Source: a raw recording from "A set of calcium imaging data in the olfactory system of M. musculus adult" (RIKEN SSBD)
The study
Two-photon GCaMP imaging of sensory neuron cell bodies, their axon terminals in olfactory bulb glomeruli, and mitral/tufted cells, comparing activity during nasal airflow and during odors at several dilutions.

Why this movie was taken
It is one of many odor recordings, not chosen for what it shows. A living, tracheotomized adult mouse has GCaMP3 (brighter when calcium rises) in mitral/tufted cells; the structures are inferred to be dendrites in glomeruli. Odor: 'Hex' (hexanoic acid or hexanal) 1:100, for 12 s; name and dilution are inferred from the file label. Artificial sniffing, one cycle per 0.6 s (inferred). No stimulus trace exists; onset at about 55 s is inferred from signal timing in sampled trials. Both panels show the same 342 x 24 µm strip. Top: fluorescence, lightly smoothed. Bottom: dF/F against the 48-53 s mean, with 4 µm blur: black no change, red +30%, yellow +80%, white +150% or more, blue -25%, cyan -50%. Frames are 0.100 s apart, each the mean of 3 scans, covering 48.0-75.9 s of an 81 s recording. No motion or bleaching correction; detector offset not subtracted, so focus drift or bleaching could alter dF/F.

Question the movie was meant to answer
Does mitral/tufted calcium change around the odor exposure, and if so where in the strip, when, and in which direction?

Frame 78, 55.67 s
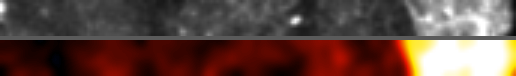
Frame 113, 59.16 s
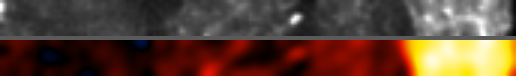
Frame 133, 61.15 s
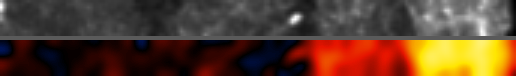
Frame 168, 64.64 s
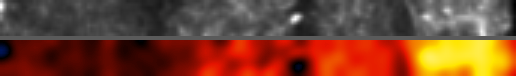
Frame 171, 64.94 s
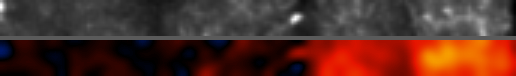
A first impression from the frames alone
The weak glomerulus builds up over seconds and is near its strongest just as the strong neighbour shuts down. Seen: sniff peaks grow from about +13% on the first odor sniff to +35-50% at 62-64 s. The domain fills again to about +40% at 67.73 s and about +43% at 68.3 s, while the strong glomerulus falls to baseline, then fades over several seconds. A less sensitive receptor should lose drive first as odor clears, so low affinity alone does not fit. Known: slow rises and slow returns occur in glomerular glutamate input (PMC8059884). Inference: candidates are release from lateral inhibition by the strong glomerulus, slow ligand unbinding, and residual odor. The late peaks do not exceed the best mid-odor peaks, so disinhibition is possible but not shown.

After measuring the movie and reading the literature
Weak odor module builds slowly, outlasts strong neighbor
In four of four recordings of the same patch of one mouse's olfactory bulb, a weakly responding odor module started low, was still near its strongest in the first sniffs after its strong neighbor switched off, and then faded over several seconds; the cause was not tested.

What could not be tested comes first. There is no odor sensor, airflow trace, image of sensory input or silencing experiment, so no cause is shown. All trials come from one field and probably one mouse.

What is seen: in this strip one glomerulus of mitral/tufted dendrites responds strongly to the odor and the next weakly. The weak one starts low (first odor sniff 12-26% of its best, 4/4 trials), is still at 87-105% of its best odor sniff after the odor ends (4/4), and takes 3.0-7.8 s to halve, against 0.5-0.6 s for the strong one (4/4). In the main movie it is +0.37 at 63 s and +0.34 at 67 s while the strong one falls from +0.68 to +0.31 in the last second. The build-up is multi-second in only 2/4 trials; in the others half the late level is reached in 0.4 and 0.9 s.

Could processing make this? The frames are means of three scans with 4 um blur and no motion correction. Blur mixes tissue only near borders; averaging cannot create a course of seconds; and the near and far halves of the domain agree. Dividing by a baseline without offset subtraction scales amplitudes, not times. Slow drift is present and structure correlation falls late in the odor, so a small focus contribution remains possible, but odor-locking in 4/4 and the different courses of neighboring domains argue against it as the main cause.

Disinhibition by the strong neighbor is weakly supported. Weak and strong oppose each other from sniff to sniff in only 1/4 trials, and weak's offset step exceeds all controls in 0/4. The nearly unresponsive left and middle domains do step up at offset: the four-trial mean beats all two-sniff controls, but single trials do so in only 3/4 and 2/4, and not in the main movie. Over four sniffs the middle result drops to 8/10. Spatial pattern correlation at offset is at or below the lowest control in 4/4, and raw sniff peak-to-trough in the middle domain grows in 4/4; both allow a focus or airflow change.

The nearest paper opened, PMC8059884, already describes slow facilitating and slowly ending glutamate input with hexanoic acid as an example, and in awake mice adapting strong glomeruli beside slowly increasing weak ones, with calcium following glutamate. Glomerulus-specific excitatory drive is therefore the simplest account (inference, about 0.65). What is left as new is small: persistence through a long odor in one glomerulus, and a tentative shared offset step. The likely source paper could not be opened.

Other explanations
1. RELEASE FROM LATERAL INHIBITION. Needed tests (silencing strong, imaging input) cannot be run. As cause of the slow course: about 0.1. As a small added offset component: about 0.25.
For: four-trial mean offset steps in left and middle exceed all two-sniff controls; beyond all controls per trial in left 3/4, middle 2/4; best post-odor sniff exceeds best odor sniff in left and middle 4/4. Against: weak 0/4; not beyond controls in the main movie; with a four-sniff window middle falls to rank 8/10 and weak to 2/10; no dip in left or middle when strong turns on; step is strip-wide.

2. RESIDUAL ODOR or slow unbinding, with strong silenced by adaptation. About 0.3, overlapping the best explanation. For: slow fade 4/4. Against: strong halves in 0.5-0.6 s. Needs an odor sensor.

3. FOCUS CHANGE, bleaching, scattered light. About 0.05 for the main course; about 0.3 for the offset step. For: slow drift, lower late structure correlation, pattern correlation at offset at or below the lowest control in 4/4. Against, for the main course: odor-locked 4/4; scatter from strong would fall with strong; bleaching would not raise a signal.

4. AIRFLOW CHANGE at valve closing. About 0.3 for the offset step, low for the slow course. For: raw sniff peak-to-trough in middle grows after offset in 4/4 (0.140 to 0.173, 0.160 to 0.174, 0.150 to 0.175, 0.179 to 0.213), though that measure also picks up trends. Against: fitted sniff amplitude is nearly unchanged in 3/4 and rises in _16.

5. SLOW INDICATOR. Under 0.05: strong, same GCaMP3, halves in 0.5-0.6 s.

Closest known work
PMC8059884 (opened, passages read), nearest.
Same: artificial inhalation; glomerular M/T dendrites; slow facilitating rises with hexanoic acid as example; slow returns after odor; in awake mice adapting strong glomeruli beside slowly increasing weak ones; high glutamate-calcium agreement. Differs: glutamate and jRGECO1a rather than GCaMP3; 2-4 s pulses in the passages read. Left as new: only that one weak glomerulus keeps this course through about 12 s and past the neighbor's shut-down in 4/4 trials, and a tentative shared offset step.

PMC3578271 (opened, passages): offset-locked calcium rises in juxtaglomerular cells; not M/T tufts.
PMC8127944 (opened, passages): analysis includes 1 s after the plume because inhibition can induce rebound in tufted cells, citing other work; no slow weak glomerulus in passages read.
PMC5951802 (opened, passages): M/T glomeruli on average rise fast and then decline in prolonged odor.
PMC8474650 and PMC5719977 (opened, keyword passages): adaptation of bulb output and mitral cells (from abstracts); no offset result in what was read.
PMC11908152 (opened, keyword passages): model of interglomerular normalization across concentrations; not this time course in what was read.
PMC3610170 (opened, passages): apparent offset responses can come from sniff bursts; here sniffing is artificial.
PMC6367436 (abstract only): strong lateral inhibition scarce.

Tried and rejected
- Weak-strong opposition within the odor as a sign of disinhibition: negative in 1/4 (-0.60), otherwise 0.05, 0.33, 0.12.
- Offset step in weak: beyond all controls in 0/4; absent over 3-4 sniffs (means 0.008, -0.021).
- Offset step in the main movie alone: not beyond controls (left 9/15, middle 13/15, weak 9/15).
- Longer window for middle: only 8/10.
- Pre-odor control cuts (6 per trial): left beats them in 4/4, middle in 3/4, weak in 1/4.
- Sniff-phase shift with odor: dropped; a common shift in several domains is probably extrapolation error (inference).
- Pixels 105-107 as dark-gap control: followed weak, so unusable.
- Bright-spot intensity as a focus monitor: about +0.5 in the main movie, but thresholded and possibly clipped.
- Bleed-through from strong: weak rises while strong falls, and its far half behaves like its near half.
- No author or mechanism is claimed from memory; the earlier draft's author guess for PMC8059884 was removed.

